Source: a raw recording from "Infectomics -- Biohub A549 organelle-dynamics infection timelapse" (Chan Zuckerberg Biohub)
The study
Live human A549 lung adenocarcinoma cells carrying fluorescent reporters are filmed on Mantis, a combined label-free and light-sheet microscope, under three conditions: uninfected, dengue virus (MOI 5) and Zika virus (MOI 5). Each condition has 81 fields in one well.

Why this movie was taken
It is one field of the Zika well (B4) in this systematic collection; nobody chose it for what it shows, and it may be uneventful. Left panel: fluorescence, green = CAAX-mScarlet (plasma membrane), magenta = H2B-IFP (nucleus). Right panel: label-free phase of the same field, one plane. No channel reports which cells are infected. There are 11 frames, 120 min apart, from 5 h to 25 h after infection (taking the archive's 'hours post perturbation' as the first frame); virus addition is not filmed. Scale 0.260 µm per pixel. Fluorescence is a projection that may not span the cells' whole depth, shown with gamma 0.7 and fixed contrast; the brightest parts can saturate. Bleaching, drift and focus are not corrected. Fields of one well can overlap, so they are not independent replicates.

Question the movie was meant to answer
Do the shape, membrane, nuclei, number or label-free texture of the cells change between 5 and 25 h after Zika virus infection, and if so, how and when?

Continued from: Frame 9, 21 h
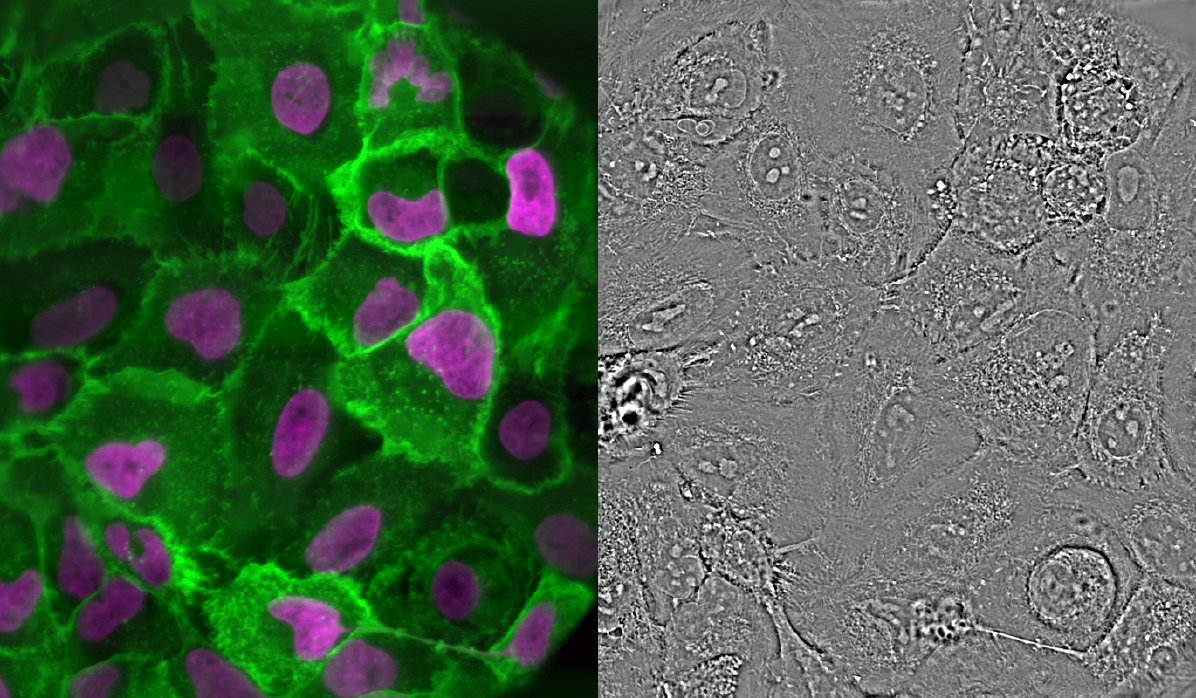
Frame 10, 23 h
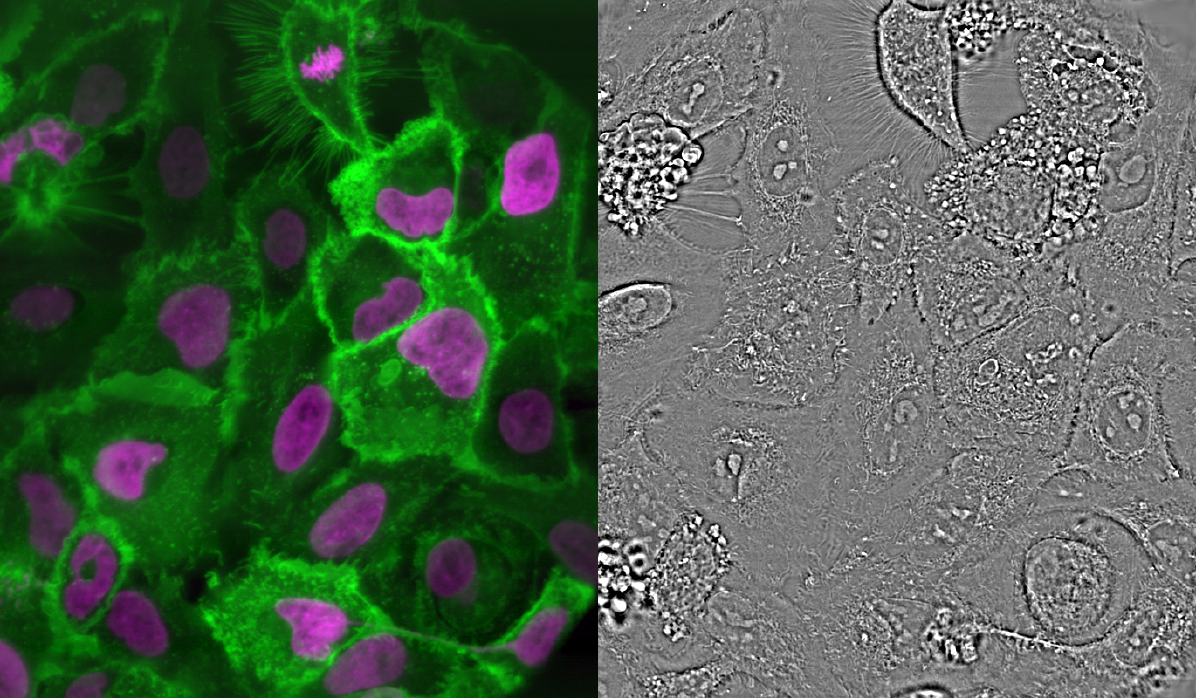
Injury becomes conspicuous between 21 and 23 h, as coarse refractile texture rises from about 4 to 9% of the field, though cells are still dividing. In the upper sheet, the spread cell at the far edge has probably begun apoptosis: where it lay, H2B is now lobed or fragmented within a cluster of refractile blebs, still tethered by strands. At the lower edge another refractile mass contains scattered H2B specks, fitting a second dying cell, and the compact granular cell's refractile mass has left its former site. Near the upper border, a cell contracts on radiating retraction fibres with H2B in a ragged plate, fitting prometaphase or metaphase. It is probably the former oval-nucleus cell; the horseshoe-nucleus cell is gone, and a granular clump nearby with a few H2B specks may be its remnant.

The kidney-nucleus cell gains coarse refractile vesicles and a finely blebbed, CAAX-rich margin. The rounded neighbour has shrunk to a sliver with a ragged, dim nucleus and no longer presses on the bright-H2B nucleus, which loses its concavity, supporting compression there. The crescent nucleus stays bent, however, so crowding explains it less well; internal ER or vesicle accumulation is plausible, and the cell below also indents more. These changes fit emerging Zika cytopathology, but infection is unmarked and many neighbours remain spread and intact.

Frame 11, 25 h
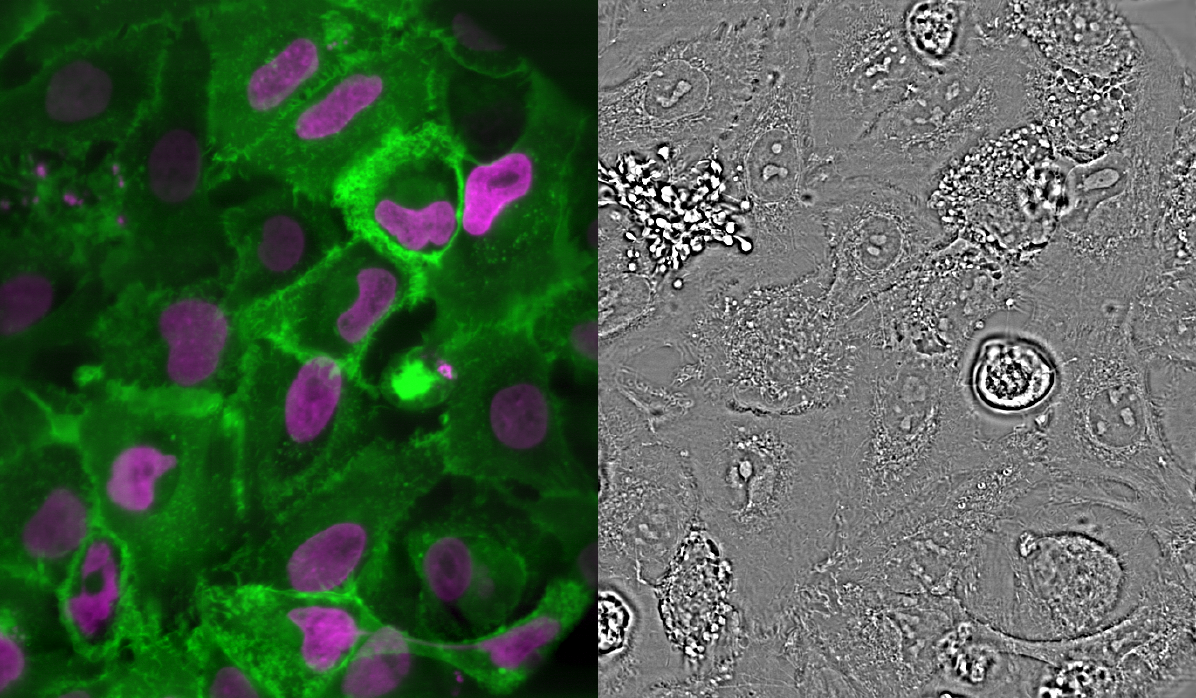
Death and division now run side by side. The triangular cell with the large notched nucleus, still spread at 23 h, has probably collapsed: at its site lie a refractile round body with dense CAAX-mScarlet and a small H2B remnant, beside reporter-poor space that neighbours have partly covered. Chromatin condensation with membrane collapse fits apoptosis, and its intracellular CAAX-lined vesicle at 23 h may have been an early sign of stress. At the far edge, the blebbing cell has broken up into scattered H2B fragments and refractile bodies, strengthening the apoptosis reading. The small cell squeezed beside the crescent nucleus is now a refractile clump without clear H2B, probably another loss.

At the upper border, the condensed plate has given way to two parallel nuclei of equal area, about 300 µm² each, in spread cytoplasm, so that mitosis very probably finished. The crescent-nucleus cell keeps its CAAX-poor perinuclear zone and blebbed margin, so this is sustained remodelling, compatible with Zika-modified ER but not specific to it. The bright-H2B nucleus bends against it again, probably by compression.

Coarse refractile texture now covers about 12% of the field, against about 1% in three uninfected fields at 25 h. Clear losses come mainly after 21 h. Both fit Zika cytopathology, though infection is unmarked and each condition is one well.

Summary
A549 cells form a motile sheet in which actin-driven spreading, adhesion, contraction and division together set cell shape. At 5 h the sheet borders bare substrate. By 11 h migrating and respreading cells have closed the main gap, about 2,900 µm² at the start, and they keep exchanging neighbours afterward. Division continues throughout: early pairs appear at 7 and 9 h, granule-rich cells divide by 19 h, and a condensed H2B plate at 23 h gives two equal nuclei at 25 h. One division fails to separate cleanly, leaving sisters joined by an H2B thread from 11 to 25 h.

Nuclear deformation comes and goes from the start, and several rounded or indented cells recover, so shape alone is a poor sign of death. From about 19 to 21 h more persistent disturbances appear. Granular cells contract and some do not respread, and one nucleus, notched at 15 h, bends into a crescent around CAAX-poor cytoplasm through 25 h. At least two cells look apoptotic by 23 h, one of them fragmented by 25 h, when another large cell has collapsed. Most neighbours remain spread with intact nuclei. Virus replication itself is never visible.

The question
Yes, chiefly late. Early changes (5 to 11 h) mostly reflect migration and division, which uninfected fields also show. The clearest late change is label-free texture: coarse refractile material covers 1 to 3% of this field until 17 h, about 4 to 5% at 19 to 21 h (partly rounded dividing cells), 9% at 23 h and 12% at 25 h. Two other Zika fields reach about 5 to 6% at 25 h, while three uninfected fields stay near 1%. Field-wide CAAX-mScarlet falls by 15 to 25% from 5 to 25 h in the three Zika fields but rises in the three uninfected ones. Countable nuclei rise here from 20 to 28 and return to 20 by 25 h; the other Zika fields end slightly lower (17 to 13, 24 to 22), whereas uninfected fields grow (11 to 26, 13 to 20, 14 to 24). Bent and lobed nuclei and some debris also occur without virus, so they are weak evidence. The timing agrees with other A549 cultures, where Zika-induced rounding began to lower impedance around 24 h (PMC9431523). A Zika effect is therefore likely, but infected cells are unmarked, cells cross field edges, uninfected fields started sparser, and each condition is one well.

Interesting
1. The crescent-nucleus cell keeps a CAAX-poor perinuclear zone from 21 to 25 h. Elsewhere Zika gathers ER into perinuclear compartments of 50 to 300 µm² that increase from about 16 h (PMC10754076), and such a mass or a large vesicle cluster could be pushing the nucleus aside. The deformation is clear, but a viral cause is a guess. Staining for viral envelope, double-stranded RNA and ER, compared with uninfected cells, would test it.

2. The notched-nucleus cell in the lower sheet and its neighbour are probably sisters, compact and touching at 9 h, and stay joined to 25 h by a thread carrying H2B, about 40 µm long at 17 h, with both nuclei drawn toward it and a small micronucleus beside one at 9 to 17 h. A chromatin bridge from faulty division is likely, because ordinary CAAX strands show almost no H2B signal. Bridges and micronuclei often accompany one another in tumour cells (PMC8080619), so this need not be viral. DNA and lamin staining with faster tracking would show when it formed and whether its envelope is intact.

3. A dark-rimmed round structure occupies a lower-sheet cell from 17 to 25 h, at the site of the rounded cell seen at 13 h, with the nucleus displaced to one side by 25 h. It may be an enclosed reporter-poor cell or a giant vacuole; persistence is clear, identity uncertain. Three-dimensional imaging, mosaic labelling and lysosomal markers, with ROCK inhibition, would distinguish them.

